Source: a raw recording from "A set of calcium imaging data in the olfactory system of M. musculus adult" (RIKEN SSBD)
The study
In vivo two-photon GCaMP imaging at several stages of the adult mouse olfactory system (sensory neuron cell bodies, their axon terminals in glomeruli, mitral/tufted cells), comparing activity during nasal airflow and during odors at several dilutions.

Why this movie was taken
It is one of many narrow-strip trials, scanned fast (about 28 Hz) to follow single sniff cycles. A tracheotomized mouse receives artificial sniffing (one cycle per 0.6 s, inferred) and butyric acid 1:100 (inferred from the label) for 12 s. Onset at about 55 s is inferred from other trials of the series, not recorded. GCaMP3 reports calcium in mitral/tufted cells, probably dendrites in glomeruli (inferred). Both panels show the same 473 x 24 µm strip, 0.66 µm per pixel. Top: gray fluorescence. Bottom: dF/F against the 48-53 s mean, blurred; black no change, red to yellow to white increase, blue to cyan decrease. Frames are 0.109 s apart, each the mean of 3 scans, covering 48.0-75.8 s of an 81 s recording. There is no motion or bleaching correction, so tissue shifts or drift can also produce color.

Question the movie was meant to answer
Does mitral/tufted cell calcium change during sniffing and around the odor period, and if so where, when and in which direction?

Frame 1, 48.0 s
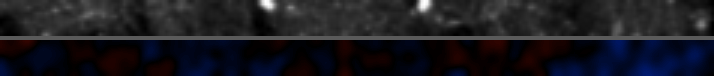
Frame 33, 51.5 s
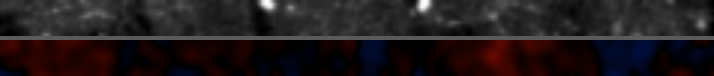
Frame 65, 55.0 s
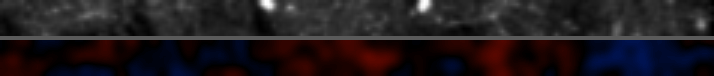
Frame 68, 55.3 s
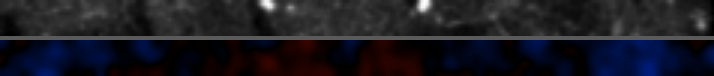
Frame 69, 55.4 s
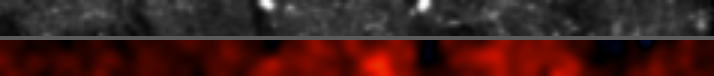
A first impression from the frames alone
The patches that dip lowest after the odor are the ones that rippled most with airflow before it. The notes match undershoot to airflow sensitivity unit by unit, and the frames suggest the match also holds inside a unit. In the outermost unit, two patches carry the strongest pre-odor swings (low at 48.8 and 53.5 s, high at 50.3 s). The same two patches are lowest from about 67.5 to 75.8 s with a weaker gap between them, and one is where the first below-mean pocket opens during the odor. In the neighbour, the strongest pre-odor focus (high at 51.5 s, low at 53.5 s) is again the deepest point near 72.1 s. This is expected if the undershoot is missing airflow-driven calcium on the same dendrites, and less expected from diffuse inhibition, drift or bleaching. A caution is that brighter or better-focused pixels may show larger dF/F in both directions. That does not easily explain the outermost unit, whose airflow patch is among the weakest parts late in the odor. The spatial match is seen by eye; the cause is inference.

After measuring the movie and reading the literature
Airflow rhythm and post-odor dip share patches
In two of five units of this olfactory-bulb strip, the spots that pulsed most with each artificial sniff before the odor sit lowest after it in all four trials, but the brightest spots match as well, so the fine match is not established; the firmer result is that the sniff-linked pulse itself mostly vanishes in those two units when the odor ends, while a neighbouring unit keeps pulsing.

The tests that would settle this, sensory-axon imaging, an airflow-off trial and raw data, cannot be run here, and the strictest available test went partly against the claim.

Before the odor, the outermost unit and a right-hand unit (U4) pulse at 1.67 Hz, the sniff rate. After butyric acid both sit about 8-12% below their starting level. The reader saw that the patches dipping lowest are those that pulsed most. In the pixels that is so: ripple and drop correlate at 0.89-0.92 in the outermost unit and 0.72-0.87 in U4, in 4 of 4 trials, and across different trials at 0.63-0.92. The early below-baseline pocket and the right-hand focus are where the note puts them.

Brightness, however, predicts the drop equally well, 0.79-0.97, with peaks on the same spots. The display floor equals some 40-75% of the signal, and such a pedestal inflates dF/F of either sign on bright dendrites. The dF/F calculation could therefore produce much of the match. With brightness controlled and ripple taken from the other trials, it passes in 3 of 4 trials in the outermost unit, 2 of 4 in its core, and none clearly in U4. U3 passes in 4 of 4, U5 in 2 of 4, U2 in none. The late-odor weakness of the outermost patch does not rescue the claim, since the undershoot begins there during the odor.

The idea fares better at the scale of whole units, in 2 of 5 units and 8 of 8 unit-trials. If the dip is missing airflow-driven calcium, the ripple should go too. It falls to 15-26% of its former size in the outermost unit and 25-36% in U4, while neighbour U2 ripples more than before, so the pulses continue. Drop divided by lost ripple is 2.9-3.5 in those units.

Several measurements go against this. The ratio scatters in U3 and U5. The decay fitted in the outermost unit predicts only 1.7-2.2, and other fits were unstable, so the expected kinetics are untested. The ripple partly returns by 75 s while the mean stays low.

What is seen is a joint loss of ripple and baseline. Why is untested: inhibition of the same cells, or weaker sensory drive. The nearest paper opened links M/T suppression to reduced glutamate drive; another links basal calcium to airflow. The presumed source paper could not be opened. This is a new case of a known kind, from one field and one odor.

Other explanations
Brightness, offset or label-fraction scaling: about 0.7 as the main cause of the patch match. For: equal or better correlation; in U4 the early odor response also predicts the drop (r 0.77-0.81). Against as sole cause: in the outermost core the early odor map does not (0.20); U3, where brightness hardly predicts the drop (-0.19 to 0.08), still shows the ripple match in 4 of 4 trials, though its ripple is weak (0.007-0.014 in the unit mean).
Inhibition of the sniff-driven cells: lowers mean and ripple alike; not excluded, about 0.3 for the undershoot.
Adaptation of sensory neurons: one form of lost drive. The outermost response adapts from about 0.4 to 0.03 during the odor, yet its ripple is still about 0.03 until offset, which argues against simple complete adaptation before offset. Not testable here.
Bleaching or drift: about 0.05. Two bright blobs that do not respond change by -0.03 to +0.04 without consistent sign, pre-odor outermost slopes vary in sign (-0.003 to +0.001 per s), and U2 stays positive. U4's pre-odor slope is -0.004 to -0.006 per s in 3 of 4 trials, so slow drift may add a little there.
Tissue shift: about 0.05; net shift at most 0.25 decoded pixels (0.5 um), changing sign between trials, while the outermost drop map repeats at 0.85-0.94.
Shared-baseline noise: rejected by the cross-trial match.

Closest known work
Nearest: PMC8059884 (opened): overtly suppressive M/T calcium responses often co-occur with glutamate falling below baseline; adapted sensory input, receptor-level inhibition or lost external-tufted drive are offered. Same: suppression as lost excitatory drive. Left as new: the clean-air ripple collapsing with the post-odor dip in 2 of 5 units here, and a not-established sub-glomerular match.
PMC13116878 (opened): stable glomerulus-specific basal calcium, lowered by nostril plugging. Differs: no post-odor or sub-glomerular map in the passages read.
PMC7378796 (opened): sniff-locked calcium in sensory axons and M/T cells. No undershoot in passages read.
PMC4585128 (opened): habituation after 30 s odor reflects reduced peripheral input. Differs: odor responses, not clean-air ripple.
PMC3610170 (opened): sniff-triggered transients summed to predict M/T GCaMP2, with habituation.
PMC6597857 (opened): clean-air inhalation responses in some superficial tufted cells; suppression detectable depending on baseline activity.
PMC4672005 (opened): M/T adaptation and concentration; nothing on this in the passages returned.
PMC6175855 (title and opening only): glomerular neuropil represents sensory input.

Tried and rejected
Rejected as main causes: noise, motion, shared baseline, bleaching. Brightness as the whole account: not rejected for U4, only weakly for the outermost unit. General rule across units: U2 shows no raw match (pooled r 0.01). Per-pixel lost ripple predicts the drop (0.77-0.95 outermost core and whole, 0.65-0.83 U4; with brightness controlled 0.37-0.63 outermost, 0.50-0.54 U4), but here lost ripple and drop come from the same trial, so shared error is not removed. Indicator-decay test: attempted, unstable. Tight link between ripple recovery and mean recovery: not seen. One script failed with a format error and was rerun. Processing: dF/F division without offset subtraction could produce much of the patch match; the 4 um blur merges neighbours and leaves, by estimate, 15-20 independent patches per unit; three-scan averaging and 8-bit colors cannot create the ripple loss. Only 48.0-75.8 of 81 s is shown, so full recovery is unseen.

